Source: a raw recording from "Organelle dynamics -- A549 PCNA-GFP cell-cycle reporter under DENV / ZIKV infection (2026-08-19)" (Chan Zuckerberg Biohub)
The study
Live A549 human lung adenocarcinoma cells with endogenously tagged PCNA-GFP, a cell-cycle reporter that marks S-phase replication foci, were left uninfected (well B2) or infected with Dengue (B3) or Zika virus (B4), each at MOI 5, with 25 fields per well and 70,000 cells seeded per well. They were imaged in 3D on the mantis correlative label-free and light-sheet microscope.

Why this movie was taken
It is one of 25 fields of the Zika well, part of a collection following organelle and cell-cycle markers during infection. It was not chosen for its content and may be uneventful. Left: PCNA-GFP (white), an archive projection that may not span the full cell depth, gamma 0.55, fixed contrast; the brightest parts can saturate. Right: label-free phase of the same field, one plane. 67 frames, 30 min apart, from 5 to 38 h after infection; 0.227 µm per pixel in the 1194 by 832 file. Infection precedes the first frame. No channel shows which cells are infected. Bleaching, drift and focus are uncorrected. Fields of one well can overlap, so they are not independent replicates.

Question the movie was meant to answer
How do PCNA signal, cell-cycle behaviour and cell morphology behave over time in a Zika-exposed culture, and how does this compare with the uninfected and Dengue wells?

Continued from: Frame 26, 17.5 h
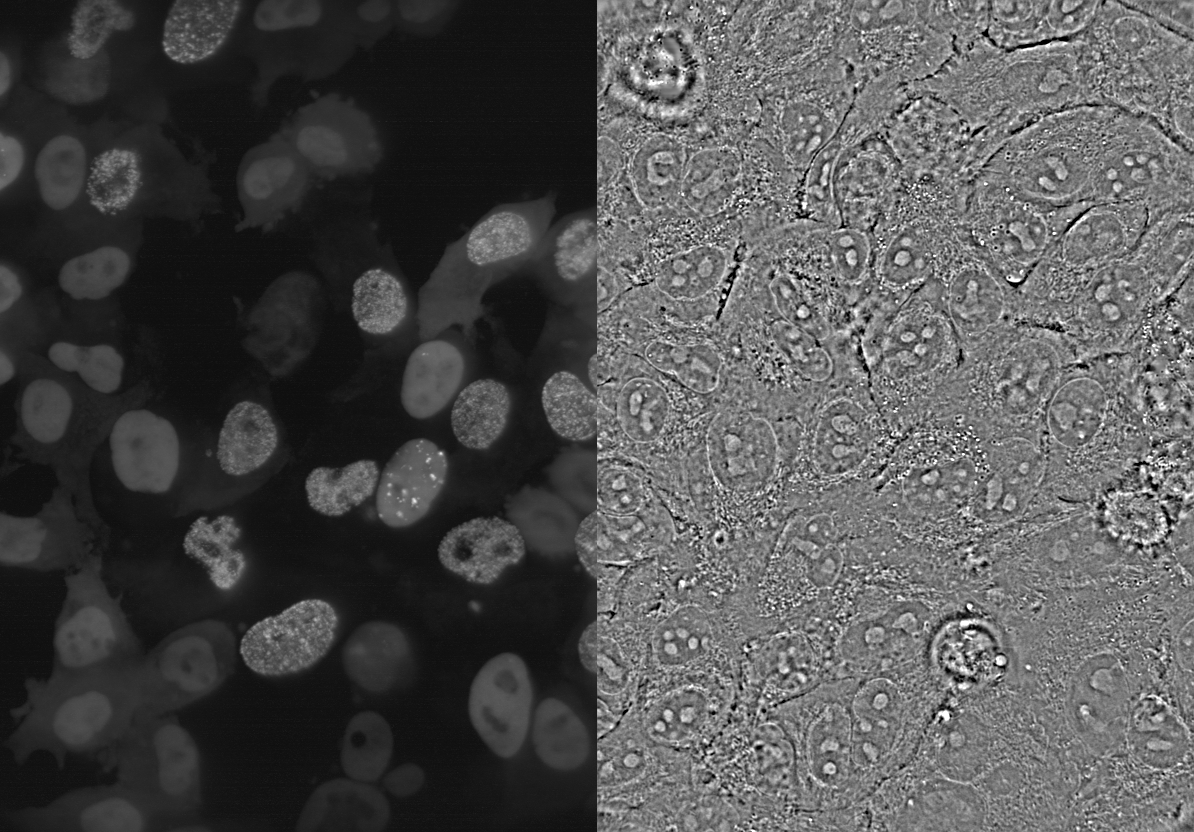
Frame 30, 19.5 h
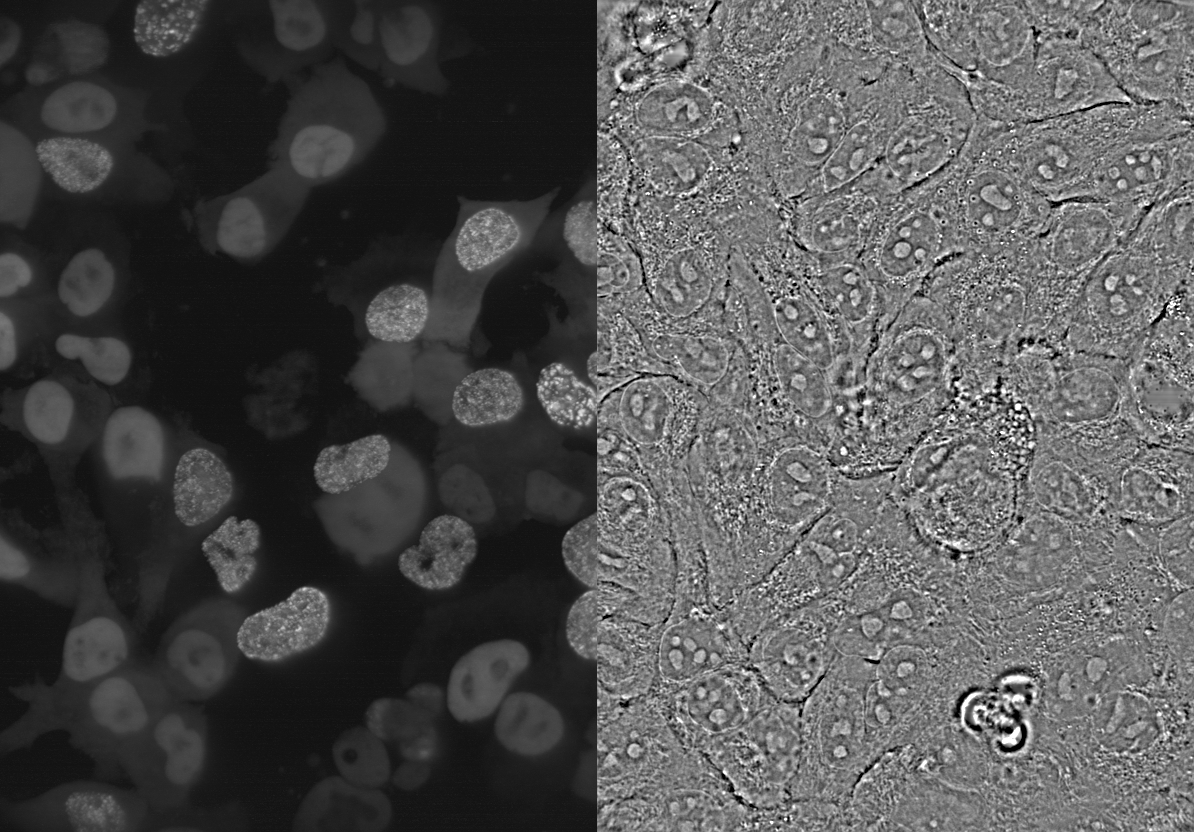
The two central G2 cells enter mitosis, while the dying cell breaks apart, so the culture is still proliferating with only sparse death. The upper cell, nearly free of foci since 16.5 h, is round with dispersed PCNA by 19.0 h. A darker band across it is probably the metaphase plate, whose condensed chromatin excludes the clamp. Two daughters follow by 19.5 h, so chromosome segregation is fast and apparently normal. The lower nucleus sheds its last dots by 18.0 h, and its PCNA fills the enlarged, rounding cell by 19.5 h, a G2 of roughly 1.5 h.

The right-of-centre daughters are flat by 18.5 h and regain distinct but dim nuclei by 19.0 h, about 1.5 h after they separated, so envelope re-formation and import still work. A bottom-left nucleus gains fine foci by 19.5 h, probably entering S, while a right-edge nucleus coarsens toward late S.

The dead cell below centre separates into several refractile bodies, strengthening the case for apoptosis. Zika's role remains unresolved.

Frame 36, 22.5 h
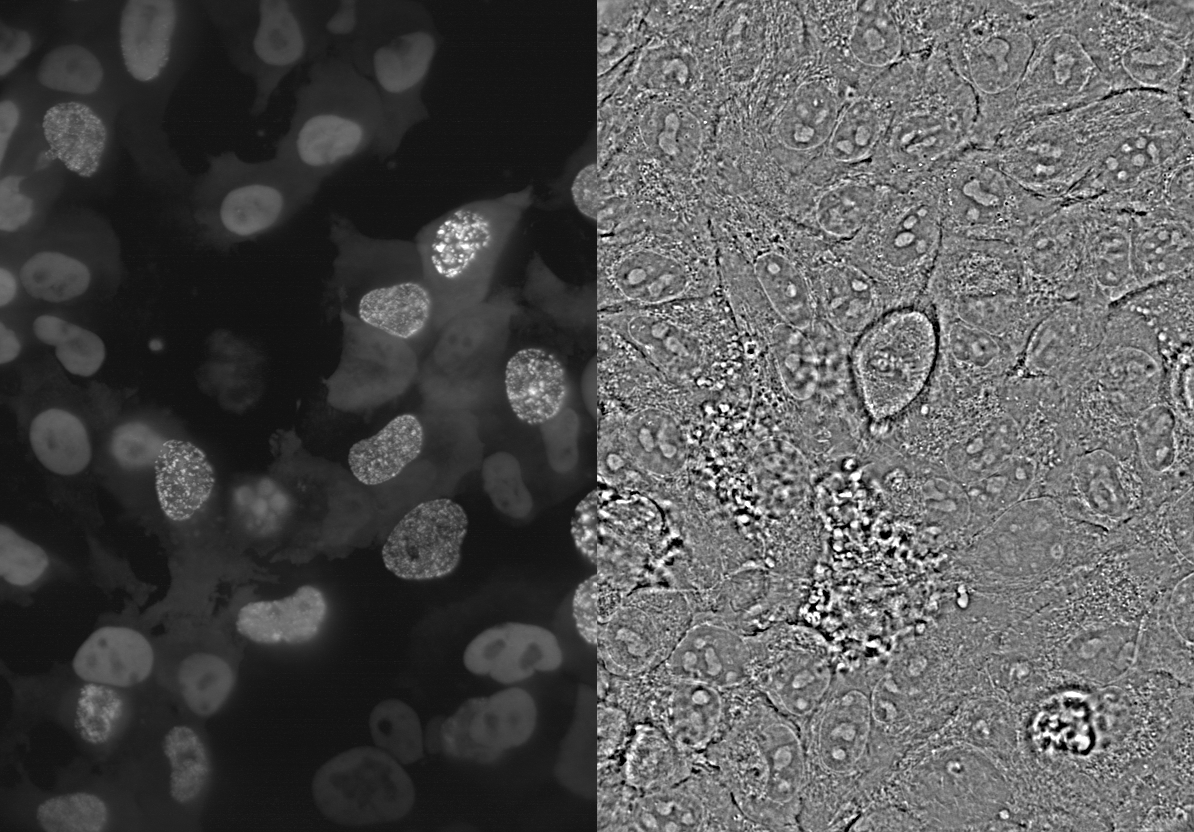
Death now becomes more frequent and locally clustered, while neighbouring cells still cycle. The deeply lobed nucleus left of centre shrinks with its S-phase foci by 21.0 h, then breaks into smooth PCNA-filled globules by 21.5 h, within a granular cell. That fits apoptosis during replication. By 22.5 h the granularity covers more than one cell: the nucleus just below abruptly exchanges dense foci for hazy PCNA without first clearing to late-S clusters, so replication has probably collapsed, though rapid G2 entry is possible. Another granular area lies to the upper left, and one at the left edge. In other work Zika causes cytoplasmic vacuolation and death, but without an infection marker, neighbour stress or phototoxicity remain alternatives.

The lower central mitotic cell divides by 20.0 h and its daughters spread. A right-edge nucleus loses late-S clusters by 20.5 h, the upper right-of-centre nucleus gains them by 22.0 h, and two bottom-left nuclei gain foci, so the cycle is not globally blocked.

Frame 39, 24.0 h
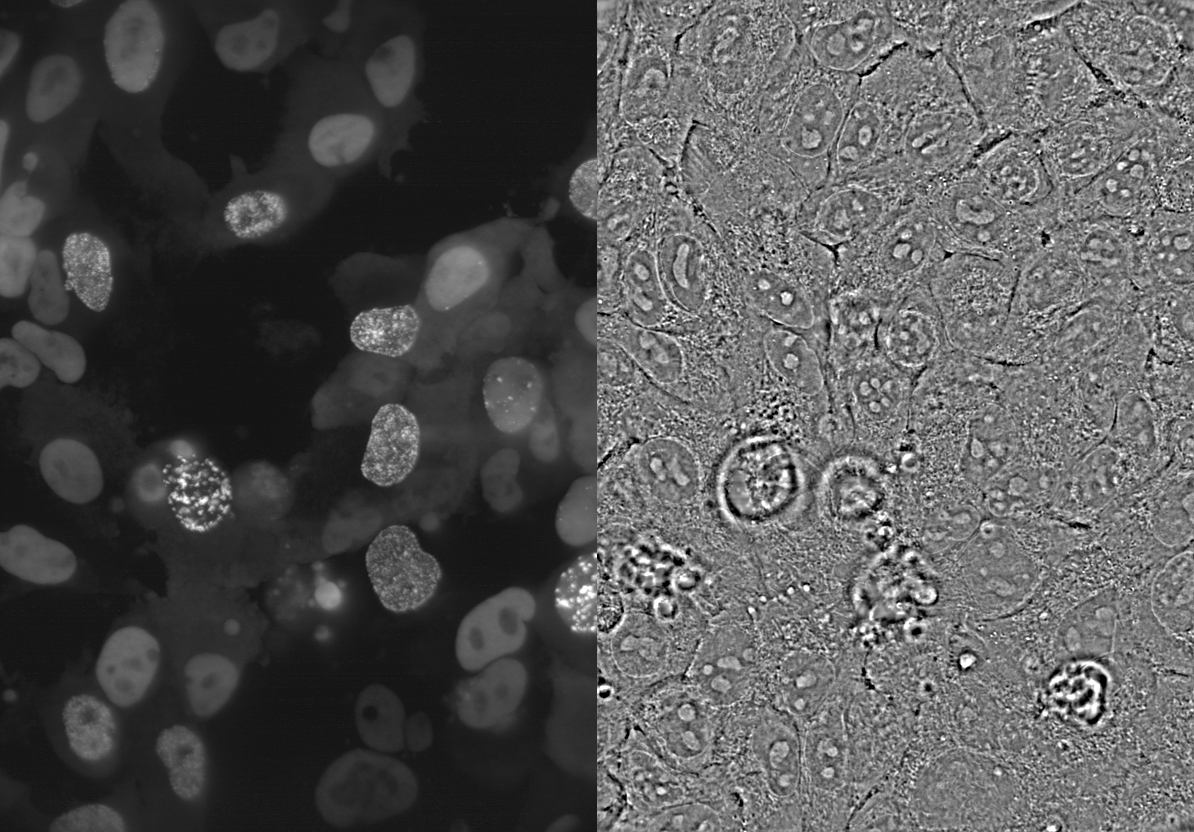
Death spreads through the left-of-centre cluster while cells around it keep replicating and dividing. The nucleus that lost its foci at 22.5 h breaks into PCNA-filled globules by 23.0 h and its granular cell contracts, so replication collapsed as the cell died; rapid G2 entry is now ruled out. The granular area to the upper left becomes another probable death: its foci-free nucleus shrinks by 23.0 h, PCNA then forms a small ring, and the cell rounds up. Beside it, an S-phase nucleus still coarsens into late-S clusters, so death is not confined to S phase and does not immediately stop a neighbour's forks. Spreading Zika damage could produce this cluster, but so could local stress.

The bright upper right-of-centre nucleus loses its clusters between 23.0 and 23.5 h, and the right-hand nucleus retains only sparse dots by 24.0 h, both approaching G2. The smooth upper-central nucleus gains foci by 23.5 h, entering S. Two PCNA-negative cells in phase complete division.

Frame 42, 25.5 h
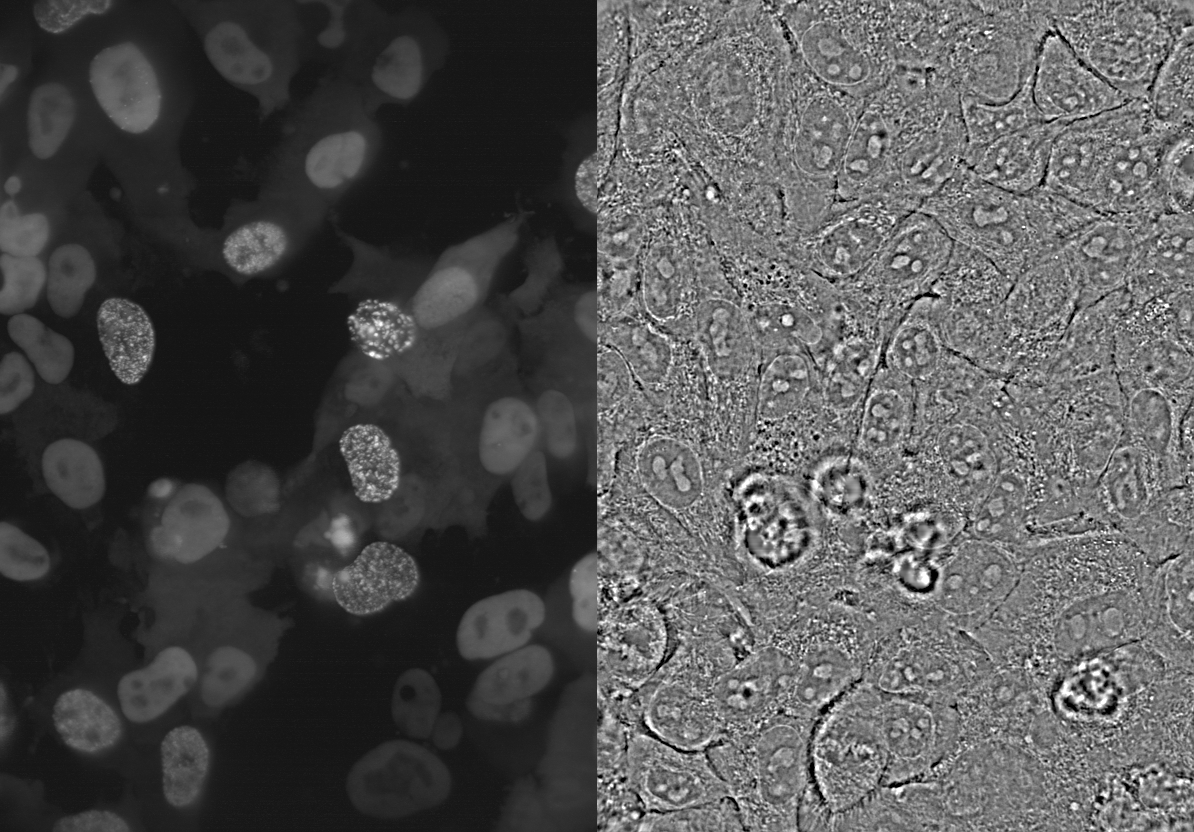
Replication runs to completion right beside the dying cells, so death in this cluster does not halt a neighbour's forks. The late-S nucleus left of centre reduces its dense clusters to fewer, separate ones by 24.5 h. By 25.0 h it is almost smooth with a few residual dots, about 10 h after it entered S, and at 25.5 h it remains intact, as clamps unload on entry into G2. The granular rounded body overlapping it in phase is therefore probably a dead neighbour lying against it.

The right-edge nucleus loses its large clusters within 30 min, and the right-hand nucleus sheds its last dots by 24.5 h. The upper right-of-centre nucleus coarsens toward late S. Its neighbour, smooth since 23.5 h, has not divided, but about 2 h of G2 is not yet an arrest.

Apoptotic bodies below centre lie in the dent of an S-phase nucleus, which is kidney-shaped yet keeps its fine foci. This nucleus was already lobed when it entered S and notched at 23.0–23.5 h, so pressure from the bodies need not explain its shape; engulfment is possible but unproven. A granular, blebbed patch at the bottom right by 25.5 h is probably another death, outside the original cluster. Zika remains a plausible but untested cause.

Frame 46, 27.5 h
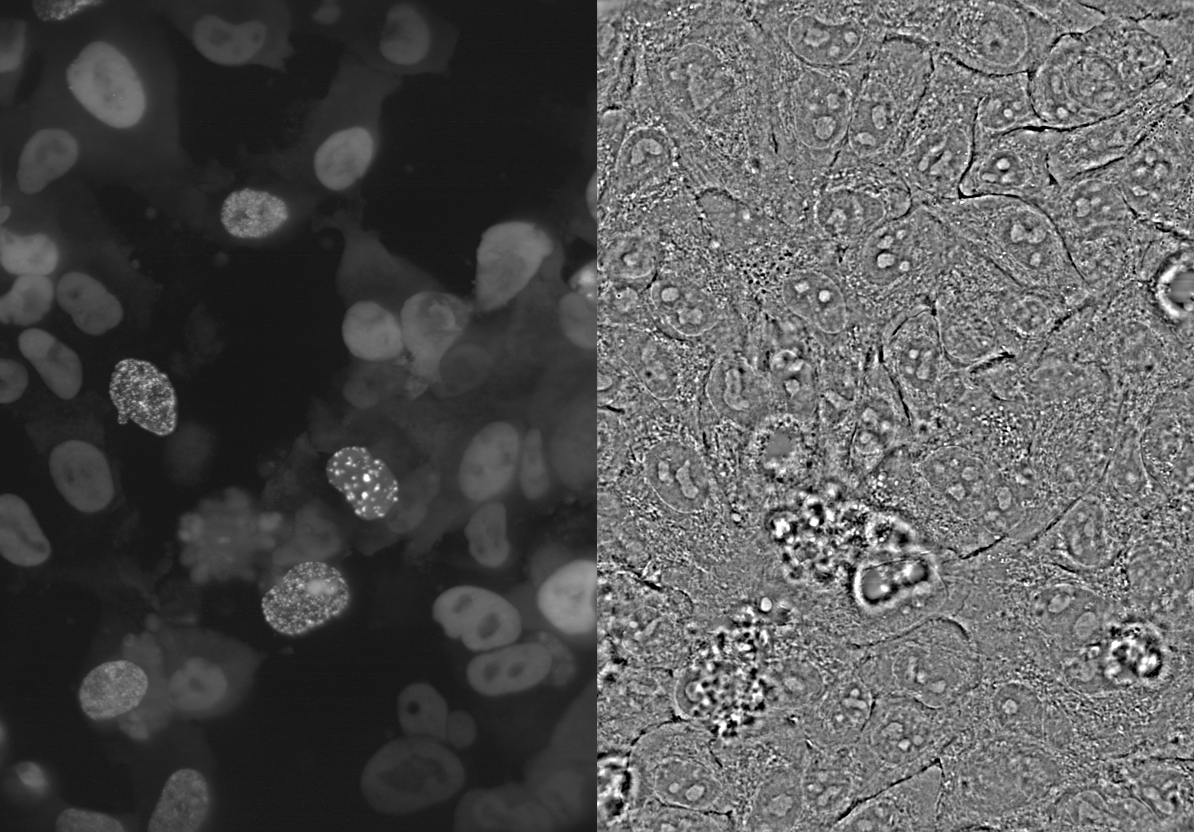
The cycle and cell death now run side by side: two more cells burst while neighbours finish replicating and divide. The upper right-of-centre cell, smooth since 23.5 h, is round with a clamp-excluding metaphase band at 26.0 h and two blebbing daughters by 26.5 h. Its G2 of about 2.5 h was therefore not an arrest. The late-S nucleus beside it drops to sparse dots within 30 min and is nearly smooth by 27.5 h, entering G2. The central nucleus gathers PCNA into a few large clusters.

The left-of-centre nucleus that finished S around 25 h stays intact through 27.0 h, then its cell breaks into PCNA-filled blebs by 27.5 h, probably dying in G2. A lower-left cell with smooth PCNA bursts by 26.5 h, while an adjacent S-phase nucleus keeps its fine foci. Completing S clearly does not protect a cell. Zika remains a possible cause.

The kidney-shaped nucleus becomes oval again and keeps replicating. It had also been lobed at 17–20 h, before any debris lay against it, so its envelope is probably just pliable, and pressure from apoptotic bodies is at most part of the cause.

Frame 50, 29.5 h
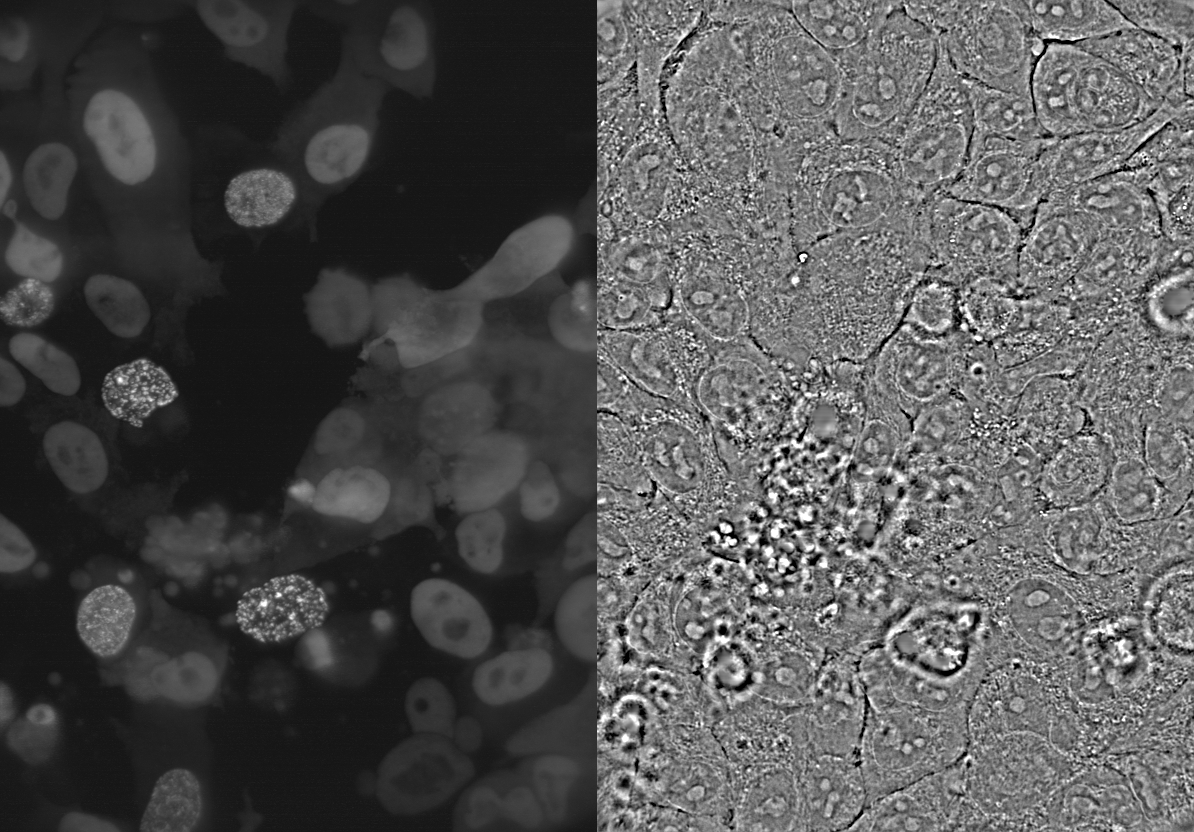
Replication and division continue directly beside dying cells, so damage spreads cell by cell and does not stop the cycle across the culture. The central nucleus drops its large late-S clusters for a few dots within 30 min, about 12.5 h after entering S, and is smooth by 29.0 h, as clamps unload on entry into G2. The formerly kidney-shaped nucleus coarsens its fine foci into larger clusters by 29.5 h despite PCNA-filled debris lying against it. The nucleus beside the burst lower-left cell also keeps its foci. A left-edge nucleus gains foci by 28.5 h.

The upper right-of-centre nucleus, nearly smooth since 27.5 h, sits in a round cell with dispersed PCNA at 29.0 h and becomes two rounded daughters by 29.5 h. Farther right, the nucleus that shed its last dots by 24.5 h loses its boundary only at 28.5 h, when PCNA fills the enlarged cell; two probable daughters follow by 29.0 h. Its G2 of about 4 h is the longest yet seen to end in division.

The left-of-centre and lower-left dead cells shed apoptotic bodies among their neighbours. A granular cell just above, with little detectable PCNA, is probably dying too. Zika remains a possible but untested cause.

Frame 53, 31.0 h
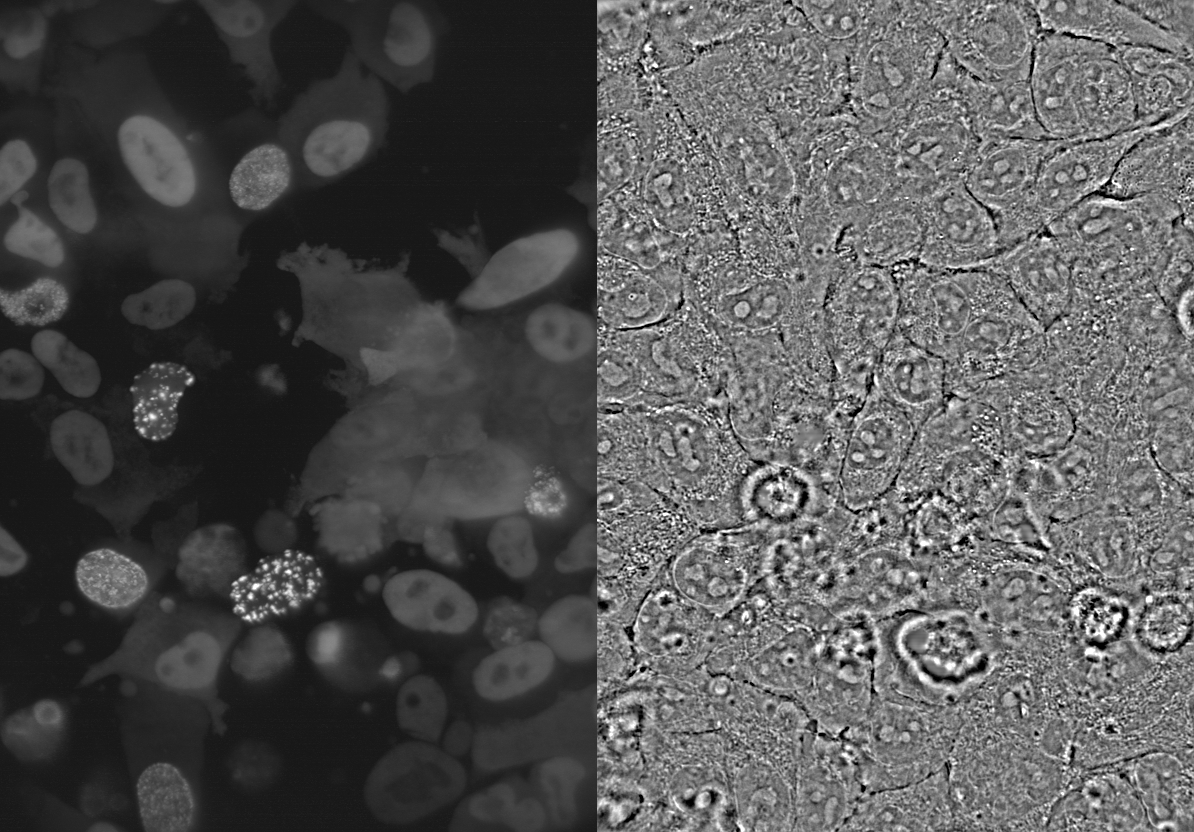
Mitosis still proceeds among the debris. The central nucleus, smooth from 29.0 h, spills its PCNA through the cell by 30.0 h as its envelope breaks down. By 30.5 h the cell is round, with a faint clamp-poor band that is probably the metaphase plate. By 31.0 h a smaller blebbing body lies in its place, as in a cell leaving mitosis, but a second daughter cannot be separated from the overlapping sheet. G2 lasted about 1 h from the last dots, or 2 h from the loss of the clusters. The two rounded daughters from 29.5 h respread with ruffled margins but still lack distinct PCNA nuclei.

Next to the dead cells, the formerly kidney-shaped nucleus gathers PCNA into larger clusters on a clearer nucleoplasm, as in late S. The irregular nucleus left of centre keeps fewer clusters by 31.0 h, but it also narrows and indents, so late S or early damage could explain it. A small right-hand nucleus abruptly gains dots, through S entry or condensation in a dying cell.

Refractile debris thins in the central cluster, probably by detachment or engulfment, while a granular rounded cell at lower right suggests continuing death.

